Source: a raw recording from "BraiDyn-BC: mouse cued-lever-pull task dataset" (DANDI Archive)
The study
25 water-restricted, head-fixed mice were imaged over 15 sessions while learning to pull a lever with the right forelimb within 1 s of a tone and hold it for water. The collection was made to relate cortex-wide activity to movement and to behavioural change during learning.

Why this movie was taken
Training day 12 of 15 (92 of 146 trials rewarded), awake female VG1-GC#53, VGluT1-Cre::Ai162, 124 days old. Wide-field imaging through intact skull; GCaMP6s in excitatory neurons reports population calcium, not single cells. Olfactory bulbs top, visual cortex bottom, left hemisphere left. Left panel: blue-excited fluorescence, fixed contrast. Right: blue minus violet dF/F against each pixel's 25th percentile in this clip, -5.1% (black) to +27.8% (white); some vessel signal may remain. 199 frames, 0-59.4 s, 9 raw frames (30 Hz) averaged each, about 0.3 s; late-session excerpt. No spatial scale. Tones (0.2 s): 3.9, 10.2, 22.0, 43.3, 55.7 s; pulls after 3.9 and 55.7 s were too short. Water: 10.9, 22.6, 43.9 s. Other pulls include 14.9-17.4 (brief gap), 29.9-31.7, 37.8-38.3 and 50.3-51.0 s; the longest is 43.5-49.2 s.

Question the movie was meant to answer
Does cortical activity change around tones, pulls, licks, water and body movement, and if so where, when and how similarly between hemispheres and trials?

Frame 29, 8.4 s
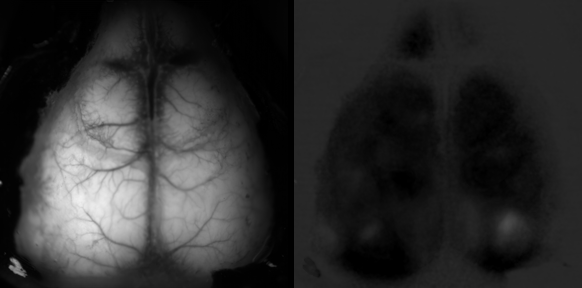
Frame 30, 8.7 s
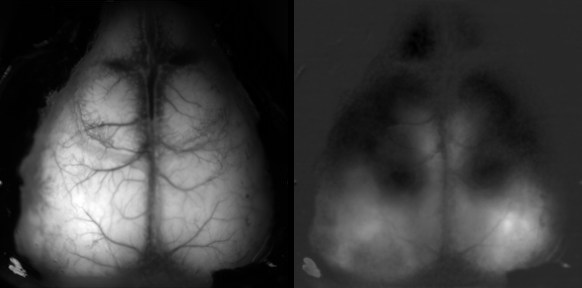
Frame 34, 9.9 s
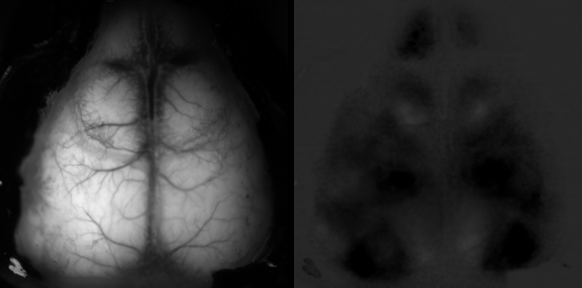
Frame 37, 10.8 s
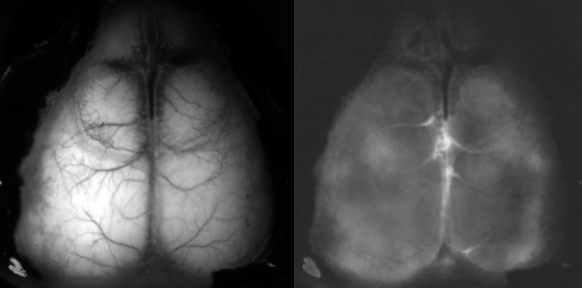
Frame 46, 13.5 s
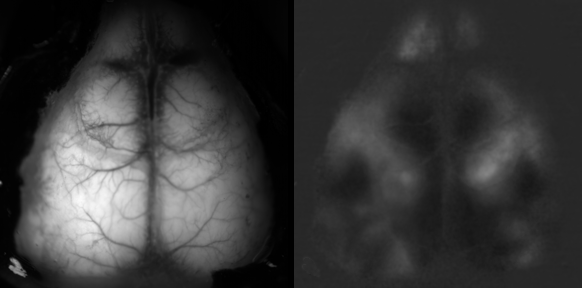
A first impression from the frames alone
Visual cortex appears to switch between two fixed subregions: anterolateral in stillness, posteromedial around movement. Seen: in quiet periods the active site is anterolateral with low cortex behind or medial to it (8.4, 21.0, 37.2, 40.5 s, left at 42.3 s). Around or after movement the active patch is posteromedial (16.8, 18.6, 27.0 on the left, 52.5 s). At 18.6 and 20.1 s the right anterolateral site is a compact low hole beside a raised posteromedial patch; by 21.0 s that same site is the bright focus. The notes treat this as one visual area turning on and off. A fixed site changing sign while its neighbour does the opposite is hard to explain by global blood or arousal change. Inference: different retinotopic parts of primary visual cortex, or primary against higher visual areas, could be engaged as gaze, the view of the paws or movement signals change.

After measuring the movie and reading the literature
Shifting hot spots in a mouse's visual cortex
In one mouse's one-minute clip, activity in the right visual cortex leaned toward a front spot in 10 of 13 still periods and a back spot in 11 of 13 moving periods, but the two spots mostly rose and fall together, most peaks were elsewhere, and none of five other clips repeated the lean clearly.

The reader proposed that visual cortex switches between two fixed places, anterolateral in stillness and posteromedial around movement. The tests that would decide the cause (full sessions, eye position, a retinotopic map) could not be run, and the test of repetition went against a general rule: 0 of 5 other movies show it clearly.

The places themselves are real. On the right an anterolateral focus returns to within a few pixels at 8.4, 21.0 and 54.3 s, and a posteromedial patch is bright at 16.8 and 18.6 s and the low point at 37.2 and 42.3 s. Blue fluorescence alone gives the same traces, so blood correction did not create them.

A switch is not what the traces show. The places rise and fall together (r 0.62 to 0.78), one shared component carries 81% of visual variance, and 106 of 174 clear right-hand peaks were at neither place. The dark hole at 18.6-20.1 s and the bright peak at 21.0 s lie about 12 pixels apart, although both places rose.

Some results favour the reader. The anterior site was higher in 10 of 13 still 2 s bins and the posterior in 11 of 13 moving bins; no random pair of visual points among 600 was as weakly coupled. Between 18.6 and 20.7 s one site rose while the other fell. The same mouse on day 7 leaned the same way (10 of 14 and 9 of 12, p 0.17). But the sites were picked from this clip, the p of 0.03 is the smallest its test allows, 5% of random pairs match the movement correlation, the left side is weak (p 0.20), day 8 shows nothing or the reverse, and three other mice show nothing on the right. Day 8 and the resting mouse are weak tests, because the control contrast failed there too.

I therefore favour ordinary activity: a shared state-linked signal with shifting local patterns, from which contrasting frames were chosen (about 65%). A modest movement-linked bias in this one mouse remains possible (about 30%). Averaging and baseline choice do not explain it; a one-minute excerpt might. Gaze is untested; seeing the paws is unlikely in darkness behind a light shield.

The source paper treats primary visual cortex as one region that follows the pupil. The nearest paper opened reports arousal effects that differ between visual areas. Ten searches found no two-site rule, and these data do not establish one.

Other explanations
1. A real but modest movement-linked bias within this mouse's visual cortex during task sessions, about 30%. For: 10 of 13 and 11 of 13 bins; day 7 10 of 14 and 9 of 12; random-pair test. Against: sites chosen post hoc, p at the limit, 5% of random pairs equal it, not on day 8 (3 of 9 moving) or in three other mice. Day 8 had almost no pulls or licks, so it may not test task movement.
2. Eye movement or gaze as the cause, a possible mechanism of 1, not a separate share. Untested. Saccades drive V1 even in blinded mice. A view of the paws is unlikely: darkness, light shield, infrared lamps.
3. Primary against higher visual areas: cannot tell without a retinotopic map or atlas registration.
4. Vessel, violet subtraction, averaging or clipping, under 5%. Blue alone shows the same patterns. Nine-frame averaging and the per-pixel baseline cannot create opposite changes; the baseline shifts the A>B counts, but removing the bin median still gives 11 of 13 and 11 of 13, and rho does not depend on it. Excerpting could well matter: one minute of a 30 min session.

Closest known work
PMC5883328 (opened in passages), nearest: voltage imaging; running and pupil effects differ between V1 (depolarised, then hyperpolarised) and LM (hyperpolarised). Same: visual cortex is not uniform with arousal. Differs: between areas, running and pupil, voltage. Left as new: only a possible bias between two places in the visual patch of one mouse, not established.
PMC8385384 (opened in passages): spontaneous adult wide-field calcium activity in the dark with spreading patterns around movement; no two-site claim.
PMC9534749 (opened in passages): non-visual saccade input to V1; possible cause only.
PMC5030095 (opened in passages): in darkness V1 excitatory cells largely do not respond to locomotion; cells, running.
PMC5550430 (opened in passages): induced V1 epileptic events start as standing waves in V1 and matching places; related only in form.
PMC11136495, PMC7366664: abstracts only.

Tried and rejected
Vessel or violet origin: rejected. Repeats and saturation: smallest frame-to-frame difference 1.05 grey levels over the six movies, saturated fraction about 0.0002. 13-px boxes: weaker bias than exact foci, source right -0.46, p 0.07. Burst-onset test (does anterior rise first?): suggestive in some source-mouse bursts, mixed elsewhere, output cut off, not used as a claim. Lagged load: source -0.62, -0.27, +0.43, -0.19 at 0, 2, 4, 6 s; day 7 -0.35, -0.41, +0.47, +0.28. 'After movement': still bins directly after moving ones had anterior higher in only 1 of 4 in the source, which fits the reader, but 4 of 6 on day 7. Many contrasts were tested without correction.

